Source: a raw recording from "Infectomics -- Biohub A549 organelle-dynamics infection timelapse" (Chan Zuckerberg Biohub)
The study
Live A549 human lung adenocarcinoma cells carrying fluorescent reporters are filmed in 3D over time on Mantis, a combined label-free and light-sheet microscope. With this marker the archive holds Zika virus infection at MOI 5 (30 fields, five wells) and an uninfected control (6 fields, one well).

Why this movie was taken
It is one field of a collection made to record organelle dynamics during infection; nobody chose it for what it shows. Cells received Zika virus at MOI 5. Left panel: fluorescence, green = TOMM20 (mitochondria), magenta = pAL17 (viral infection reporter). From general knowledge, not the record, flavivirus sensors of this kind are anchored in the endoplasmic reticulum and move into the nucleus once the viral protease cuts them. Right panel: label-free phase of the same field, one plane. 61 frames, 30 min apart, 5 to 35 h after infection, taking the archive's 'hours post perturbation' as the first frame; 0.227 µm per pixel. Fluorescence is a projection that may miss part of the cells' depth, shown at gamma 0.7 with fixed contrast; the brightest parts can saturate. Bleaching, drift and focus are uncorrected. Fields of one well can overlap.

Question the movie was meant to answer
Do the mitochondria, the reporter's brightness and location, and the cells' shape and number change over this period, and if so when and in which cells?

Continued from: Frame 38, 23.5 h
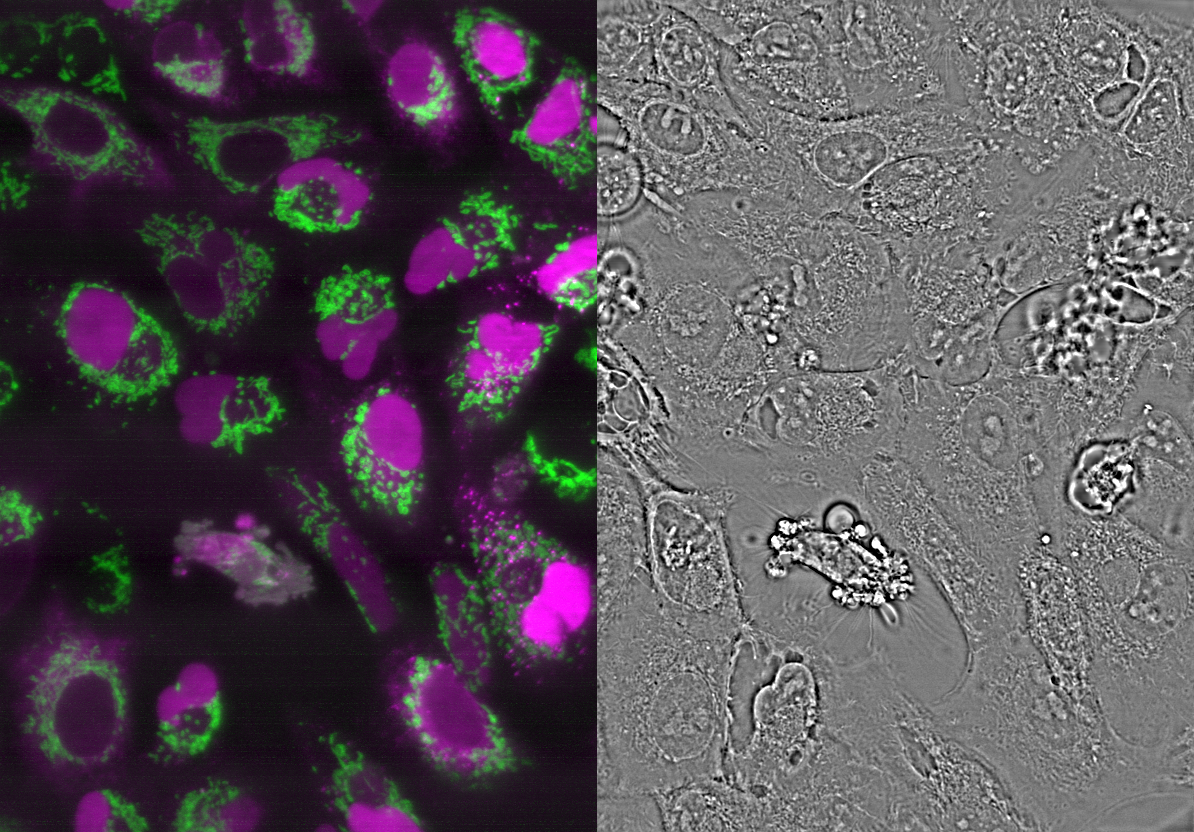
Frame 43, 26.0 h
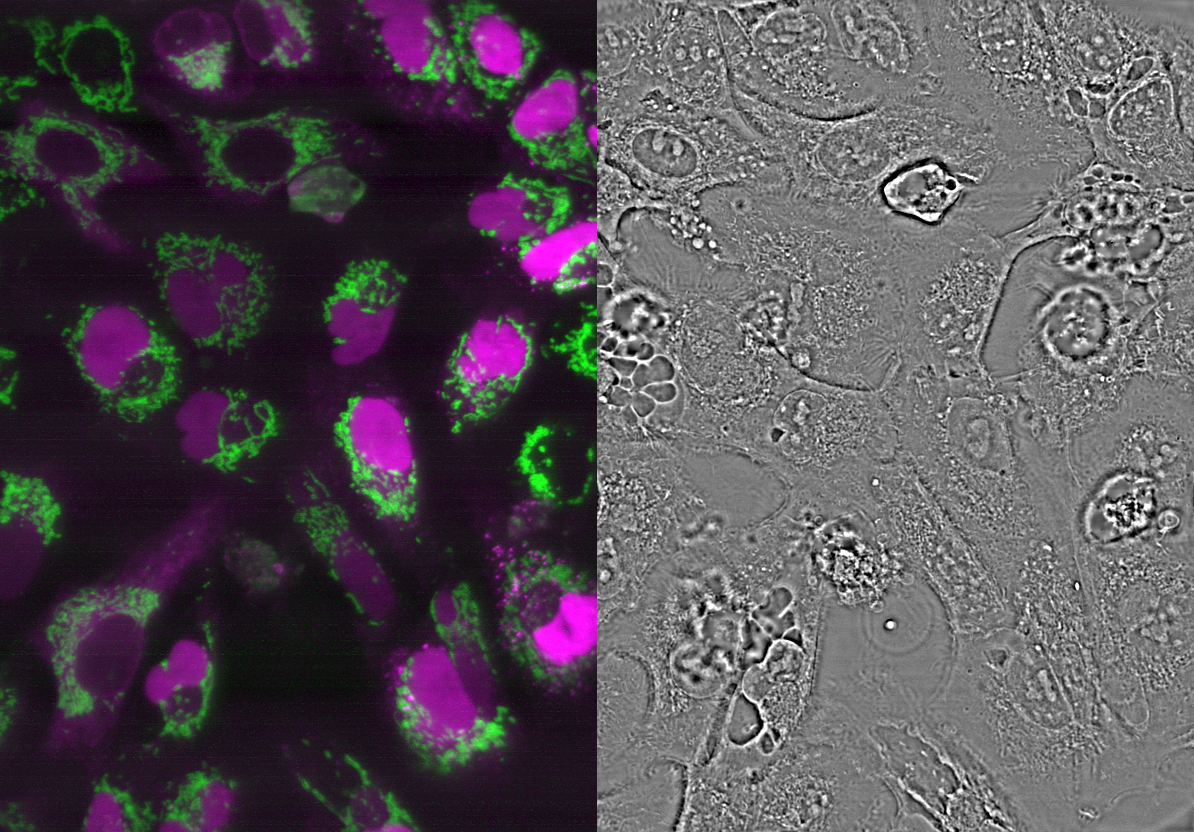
Death takes a second cell whose nucleus was bent around a mitochondria-rimmed clear zone: the upper daughter of the former ring cell, which had earlier opened and closed its edge chambers. It is intact at 24.0 h, contracted and blebbing by 24.5 h, and a compact remnant with mixed reporters by 25.5 h. That makes two deaths after the same factory-like appearance, strengthening the case for viral cytopathology. Yet similar neighbours survive, one with long mitochondrial threads around its zone. In infected A549 cells, one-sided clustering of replication sites delayed the death pathways (PMC13288479), so a zone need not mean imminent death.

The lower bright cell's remnant held its reporters until 24.0 h, then lost most of them by 24.5 h, leaving faint spherical blebs. This fits apoptosis ending in membrane rupture. The survivor below and to its left extends a long process toward the vacated space.

By 26.0 h the low-pAL17 cell left of the former gap, long contracted, also blebs and loses its mitochondrial signal. At the right edge another clumps its mitochondria into bright masses around a dark nucleus, probably stress.

Reporter conversion still spreads. The bright central cell has reached about two and a half times its pool, and nuclear pAL17 rises in the cell at lower right and in the low-expressing, double-nucleus cell left of centre, both perinuclear until about 22 h.

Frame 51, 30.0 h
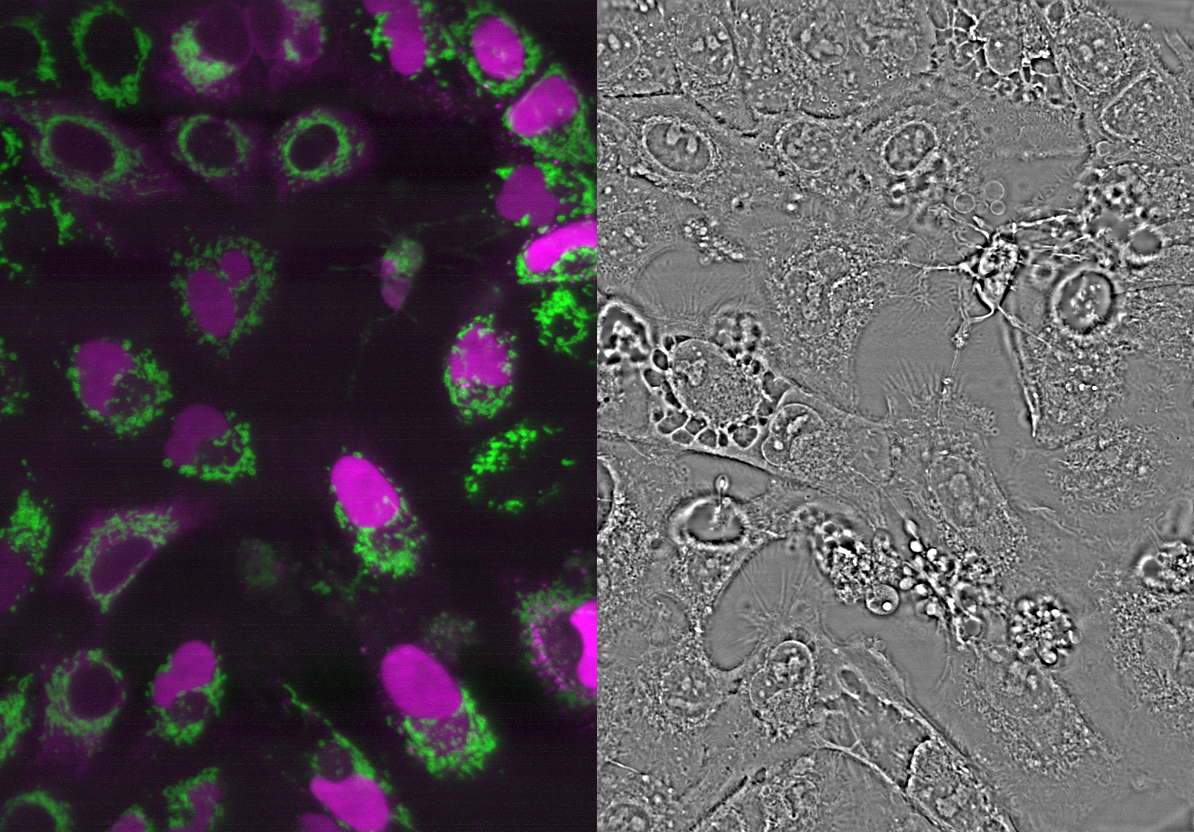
The population is now splitting: cells with reporter-poor nuclei keep dividing, while three more with pAL17-filled nuclei die. An upper cell rounds onto retraction fibres by 26.5 h and has two daughters by 27.0 h. Their nuclei still exclude pAL17 at 30.0 h, although faint reporter surrounds them, as it did their mother's nucleus. Nuclear refilling after mitosis is therefore not universal, so nuclear filling probably reflects a soluble, perhaps cleaved, form. The lower-left cell with weak nuclear pAL17 rounds at 29.0 h and has two daughters by 29.5 h.

The two daughters of the slow mitosis both die: the small one beside the lower-right bright cell blebs apart by 28.0 h, and the elongated central one, intact at 28.5 h, by 29.0 h. Both deaths are probably apoptotic, and errors in that long mitosis could have contributed as well as infection. The upper third-pair daughter is drawn into a blebbing strand at 29.0 h and reduced to a small mixed remnant by 29.5 h.

The lower-right cell, perinuclear until 24 h, now holds most of its pAL17 in the nucleus, and the bright central survivor has a mitochondria-rimmed zone beside its nucleus. The right-edge cell's mitochondrial clumps disperse into short fragments without death, so clumping was not terminal.

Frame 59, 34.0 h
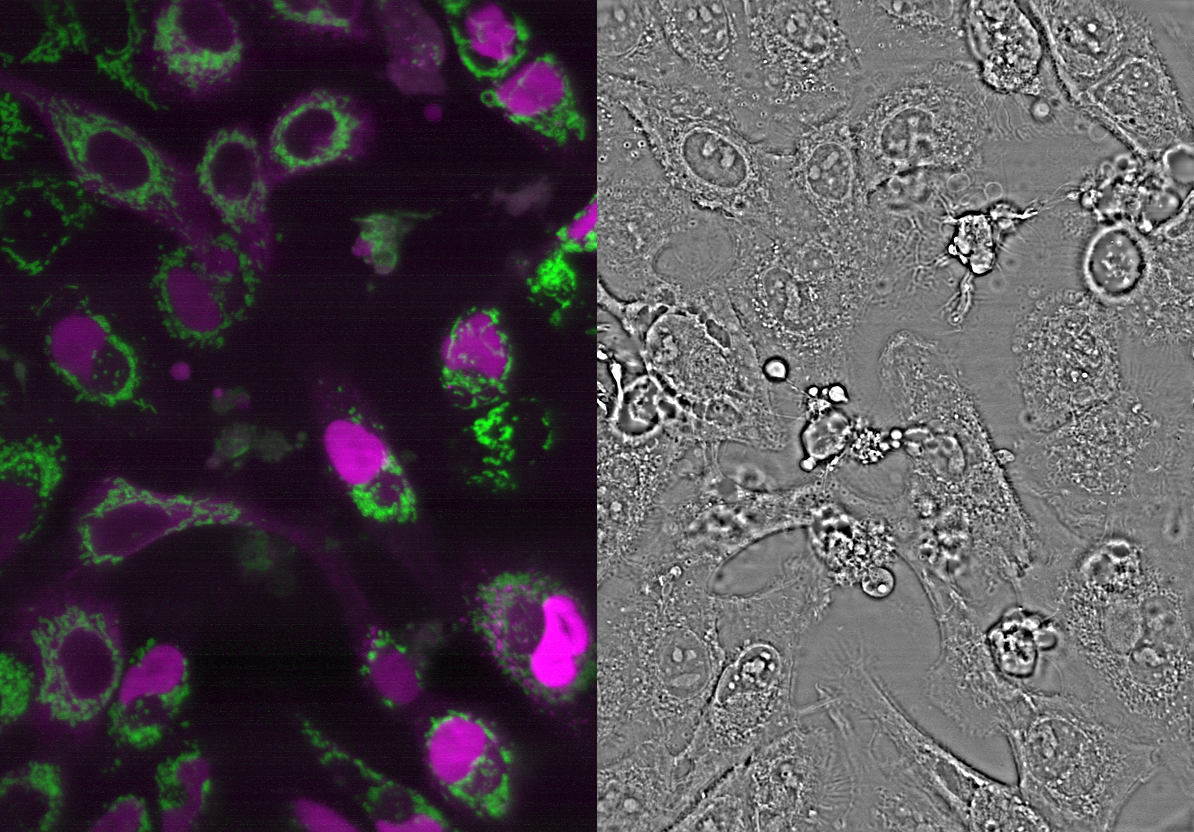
Infection-like remodelling does not block mitosis: the lower-right cell, with a pAL17-filled nucleus bent beside a mitochondria-rimmed zone, divides. By 31.5 h its pAL17 has spread through the rounding cell while mitochondria stay on one side; by 32.5 h there are two daughters, a normal pace. The split looks unequal: by 34.0 h the larger daughter has most mitochondria and a clear zone beside its nucleus, while the smaller has few mitochondria, perhaps because a bulky viral factory displaced them.

Other pAL17-positive cells die. The upper cell with edge chambers contracts and blebs by 31.5 h, then loses its mitochondrial network. The lower daughter of the former ring cell keeps a filled nucleus at 31.5 h and is only a faint ghost at 32.0 h. The lower third-pair daughter, its notched nucleus beside a zone it had held for over 15 h, collapses between 32.0 and 32.5 h, leaving faint, blebbed debris. All eight daughters of the first three divisions and the slow one are now dead, and every one had a pAL17-filled nucleus. A factory-like zone can thus last many hours before death.

The bright central survivor and the lower right-edge cell, its nucleus folded around a large zone, persist. The reporter-poor group at the upper left keeps threadlike mitochondria.

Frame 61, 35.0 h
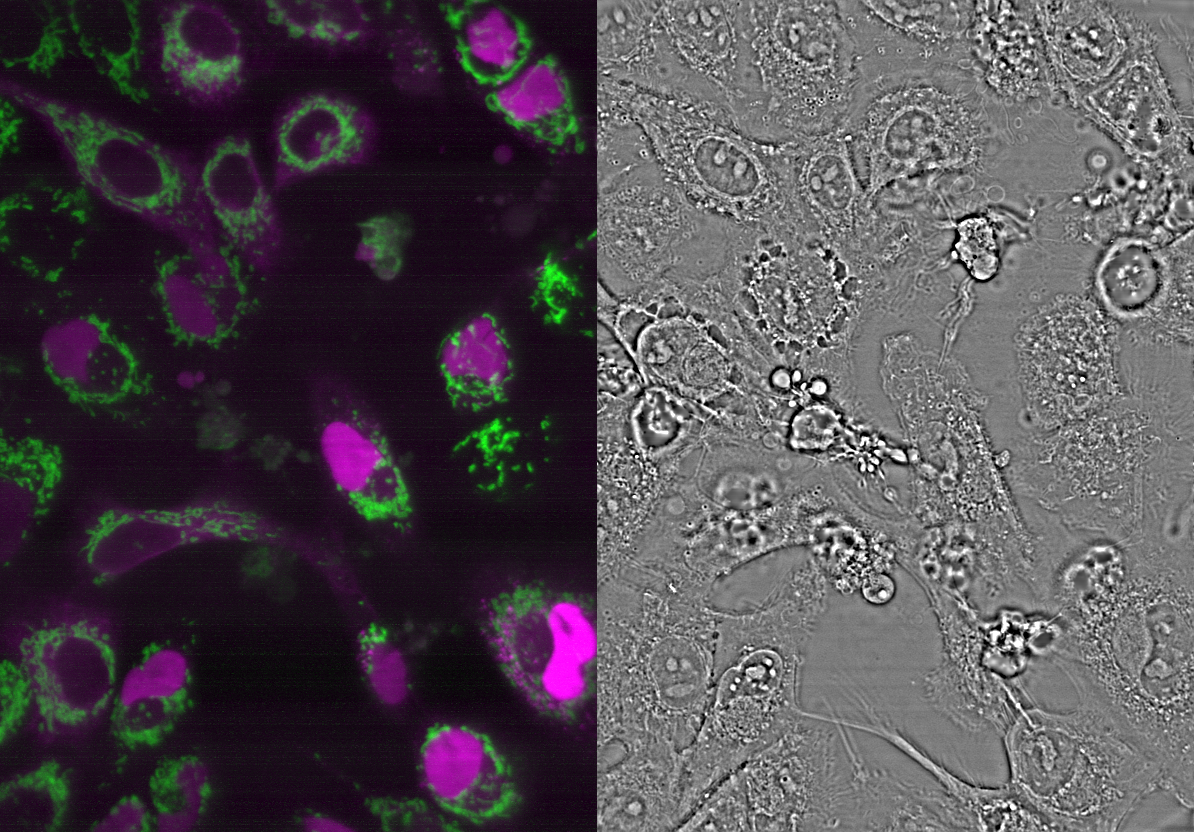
Infection-like damage and survival continue side by side to the end of the movie. In the left-central cell with a pAL17-filled nucleus, the margin pulls in, and by 35.0 h a ring of chambers separates the fibres still holding it to its surroundings. Its nuclear reporter and mitochondria persist, so this is stress contraction that may or may not be reversible, not yet death. The blebbed upper cell loses its diffuse pAL17 and becomes a granular ghost, probably as its membrane fails after apoptosis.

A cell beside the lower gap retracts to taut strands, enlarging the opening, while the long-process cell draws its nucleus and mitochondrial threads out along the gap. The small daughter elongates, its mitochondria gathering at one nuclear pole.

The brightest cells keep their mitochondria-rimmed zones beside folded nuclei. Reporter brightness and these zones suggest infection, but neither fixes when a cell dies, and several deaths could not be assigned to infection.

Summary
Zika translates its genome at the ER, where its protease cuts the polyprotein and membranes are rebuilt for replication. If pAL17 resembles known sensors, cleavage moves it from ER to nucleus. At 5 h these A549 cells were spread and motile, with threadlike mitochondria and pAL17 largely perinuclear and punctate. From about 9 h the reporter shifted cell by cell: in the upper-right pair and the lower bright cell the nucleus went from about half the perinuclear signal to four times it by 15 h, and later cells converted between 18 and 29 h. Uninfected nuclei sampled stayed near half. The cells closed the gap by 14 h and kept dividing, usually in about an hour, though some took four hours or more. From 15.5 to 16.5 h, mitochondria ringed clear zones beside lobed nuclei, resembling viral factories. Deaths began at 16.5–17 h and continued beyond 30 h: cells contracted and blebbed, then lost nuclear reporter and mitochondrial signal, probably by apoptosis followed by membrane failure. At 35 h open space and debris separated bright, remodelled survivors from a reporter-poor group with threadlike mitochondria.

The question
Largely answered. pAL17 moves to the nucleus in many, but not all, cells, starting near 9 h in the earliest and after 22 h in the latest. Mitochondria stay threadlike during that shift, rim juxtanuclear zones from about 16 h, and break into scraps mainly in dying cells. Cells contract and die from about 17 h, and nuclear pAL17 had risen hours earlier in the dying cells whose reporter could be followed. Divisions partly offset the losses, and cells entering and leaving the field prevent a reliable count. In two uninfected fields sampled over the same period, the mean total reporter faded but no nuclear shift, clear zones or comparable wave of blebbing appeared, and a second infected well showed the same nuclear shift. Infection is thus the likely cause. It is not proven for each cell: mitosis resets reporter location, and three dying cells had too little reporter to read.

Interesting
1. Mitochondria-rimmed zones beside indented nuclei may be viral factories. Confidence is moderate: in other work Zika replication sites cluster on one side of the nucleus in A549 cells and this delays death (PMC13288479), and here one cell kept a zone for over 15 h before dying. Staining for double-stranded RNA, NS3 and ER after filming, alongside uninfected cells, would test this.

2. Mitosis may be disturbed in some cells. One took about five and a half hours, dividing by 20.5 h, and both daughters died by 29 h; a low-pAL17 cell stayed rounded for about four hours before dividing at 22 h. Another, with a clear zone, divided on time by 32.5 h but gave one daughter most of the mitochondria. Viral interference could explain these events, but confidence is low with so few cases. Chromatin and spindle markers, with timing compared between infected and control cells, would test it.

3. Nuclear pAL17 separated the fates of families. All eight daughters of the first three divisions and the slow one had filled nuclei and died by 32.5 h, whereas the pair born by 27 h, from a mother whose nucleus excluded pAL17, still excluded it and survived to 35 h. Filling may report how much cleaved sensor a cell holds, and so how far infection has gone. Confidence is moderate because expression differs and the pair was followed for only 8 h. A cleavage-resistant sensor, or a protease inhibitor with a separate nuclear marker, would separate cleavage from expression.

